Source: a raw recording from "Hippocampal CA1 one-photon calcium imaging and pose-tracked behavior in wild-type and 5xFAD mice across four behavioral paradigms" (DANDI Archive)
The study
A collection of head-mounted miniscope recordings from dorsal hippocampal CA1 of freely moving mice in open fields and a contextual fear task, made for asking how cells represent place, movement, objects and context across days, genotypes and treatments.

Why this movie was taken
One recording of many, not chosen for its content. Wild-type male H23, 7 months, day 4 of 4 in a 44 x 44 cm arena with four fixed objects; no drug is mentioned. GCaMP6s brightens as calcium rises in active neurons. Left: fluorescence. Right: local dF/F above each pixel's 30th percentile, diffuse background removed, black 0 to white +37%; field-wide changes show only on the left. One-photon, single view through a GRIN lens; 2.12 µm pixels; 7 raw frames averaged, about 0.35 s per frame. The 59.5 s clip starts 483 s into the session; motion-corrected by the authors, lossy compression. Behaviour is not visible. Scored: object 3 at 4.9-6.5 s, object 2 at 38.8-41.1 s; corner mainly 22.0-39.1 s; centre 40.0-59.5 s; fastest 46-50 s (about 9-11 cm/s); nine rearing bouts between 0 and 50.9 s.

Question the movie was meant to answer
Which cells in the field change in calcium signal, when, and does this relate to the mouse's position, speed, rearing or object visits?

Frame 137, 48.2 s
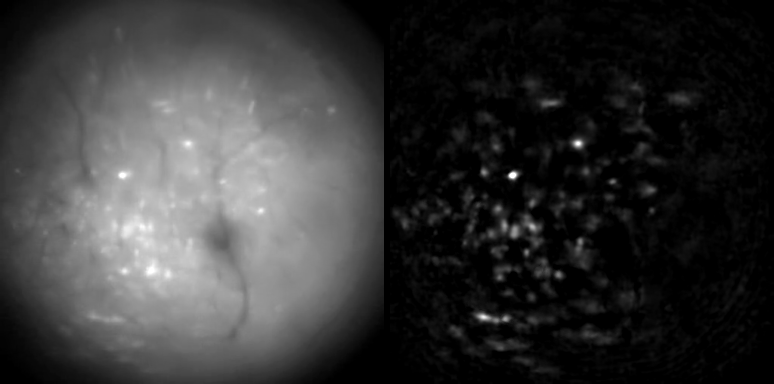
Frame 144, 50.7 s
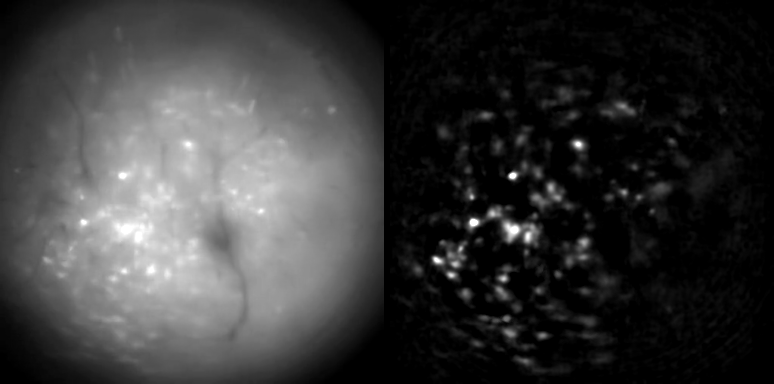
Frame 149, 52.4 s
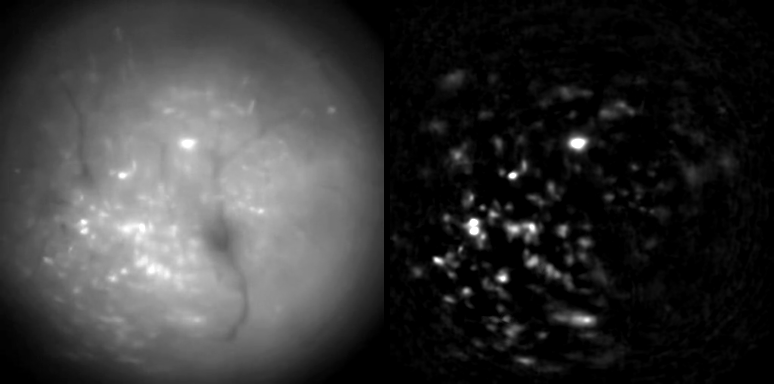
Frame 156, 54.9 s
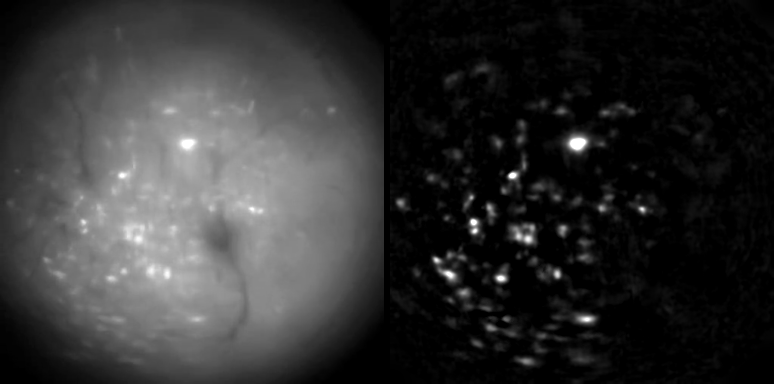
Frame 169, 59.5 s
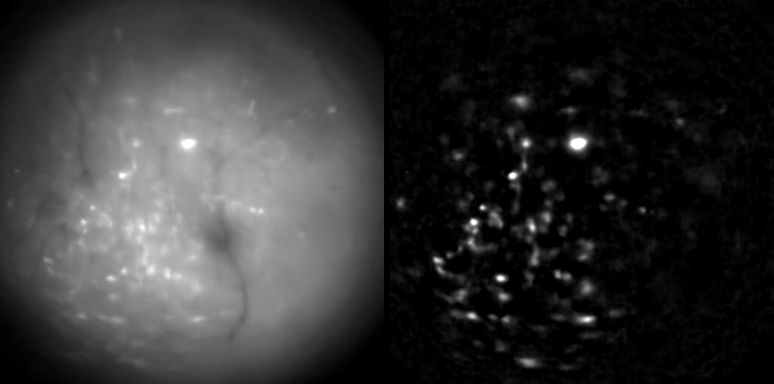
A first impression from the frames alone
One neuron fires in two phases: a moderate plateau during the run, then a jump to the strongest sustained signal in the field after the animal slows. Seen: the soma is dark at 45.7 s, visible at 47.5-48.2 s, level or slightly lower at 49.2-51.0 s, and much larger and at the display ceiling at 52.4 s, staying there to 59.5 s with almost no change. Slow GCaMP6s decay cannot explain a late climb at about 2 cm/s. Inference: a weakly driven cell may have entered a new, stronger firing state, as in abrupt place-field formation. Alternatives are place or heading tuning in the centre, an interneuron, or slow calcium handling. In other work, new place fields can form abruptly after plateau potentials. The first phase and the much larger second phase would be worth comparing with that, but spikes and position are not visible here.

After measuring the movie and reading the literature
Bright hippocampal cell steps up after mouse stops
One mouse hippocampal cell lit up moderately as the animal ran, then became about three times brighter and stayed bright for eight seconds while it was nearly still, as did a small group of other active spots (10 of 295), which fits an ordinary place or behaviour signal, though the mouse's exact position could not be checked.

The test that would decide what this cell means, its firing on other visits to the same spot, cannot be run here: the clip has one episode and no coordinates. What follows is one cell in one movie.

The signal is real. As the mouse begins its fastest run at 45.8 s, a compact soma with no compact signal in the previous 45 s brightens, ramps for 3 s, holds for about 1.5 s, falls by a fifth near the end of a rearing bout, and climbs again from 51.1 s. The display then clips its core, so I measured the unclipped halo: the second level is 3.4 times the first, 2.7-3.0 by a pixelwise fit, and steady to about 15%. Peak fits gave smaller ratios (1.4-1.9), but proved unstable on simulated clipped images. It is the largest signal of 125 sites. One source scaled 2.5-3 times reproduces the clipped area and position, although the added light is centred a few micrometres north, so a second neuron remains possible.

Could processing have made it? Seven-frame averaging and clipping blur timing and flatten the top; a projection through tissue could merge two cells; a 59.5 s excerpt ending mid-episode hides earlier activity and the end. None readily creates the second climb, which also appears in unclipped left-panel pixels, and focus and motion checks are clean.

The reader's inference, a new firing state as in place-field formation, is untested, and simpler explanations fit. In the last window 10 of 295 other sites stay active, the most of 25 windows, and 8 of the 10 began within the preceding 4 s. Against my reading: that window was picked because of the target, recent onsets are common in other windows, two sites are close neighbours, and two started long before. Slowness alone does not recruit such a group: from about 18 to 39 s only 0-3 sites are sustained, and the relation to speed is absent in this movie and present in only two of five others. Two-step shapes occur in four of five other movies, but time-reversed scans find as many. The eight earlier rearing bouts gave no rise.

I conclude (inference, about 60%) two bouts of ordinary tuned firing separated by a pause, the stronger while the mouse stayed put. The nearest paper opened, PMC13400744, shows location coding in immobility, with lower average rates than on the run; a stronger response when nearly still is the only unusual part. The dataset record reports no such event, and no dataset paper was found. The archived whole-session trace and tracking would decide it.

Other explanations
1. Two overlapping neurons, the second a few micrometres north: about 10%. For: off-centre increment and uneven octants. Against: one scaled source reproduces the clipped area and its position.
2. Abrupt formation or strengthening of a place field: about 7%. For: near-silent for 45 s, then very large and prolonged. Against: other sites are recruited at the same time, two-step shapes are common, and the order is weak then strong. Needs later visits, a backward shift and spikes: untested.
3. Rearing, heading or arousal tuning: about 10%. For: the climb starts at about the end of the 49.5-50.9 s bout. Against: after the other eight bouts core/ring never exceeds 1.067, against 1.58 after this one. Heading is untested.
4. Interneuron or slow calcium handling: about 8%. Against: long silence; slow decay cannot climb. Cell type is unknown.
5. Focus, motion or display: about 2% for the step. It may add to the 50.4-50.7 s dip, when the image moves about 1 px.

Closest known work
Nearest: PMC13400744 (opened, passages). CA1 place cells keep coding location in awake immobility; about half raise in-field firing in active immobility; stimulation during immobility induced fields in 11 of 44 cells. Same: CA1 activity at a location while nearly still. Different: head-fixed, spikes, known fields, lower mean in-field rate at rest (3.8 against 12.9 Hz). Left as new: only one calcium example, stronger at rest than on the run, in a freely moving mouse, with position untested.
PMC12483510 (opened, passages): BTSP-like field formation needs a larger formation-lap transient and a backward shift; many large solitary transients make no field. Different: repeated laps.
PMC4972538 (opened, passages): CA1 responses in a non-spatial task follow spatial tuning and brain state. Different: electrophysiology in rats.
PMC8775446 (opened, one passage): CA1 miniscope in free exploration; nothing on dwell plateaus in that passage.
PMC13247236 (abstract only): plateau-like calcium events forming odour responses; different task.

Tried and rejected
Core-trace two-step scan: failed its positive control through clipping, replaced by the annulus scan, which recovers the target. Peak-amplitude fits on clipped images: unstable in simulation. Slow speed as the sole cause of sustained activity: not supported in this movie. Weak target activity at 5 s and 40-43 s: difference maps show diffuse or displaced signal. Day 1 identity: registration too weak.

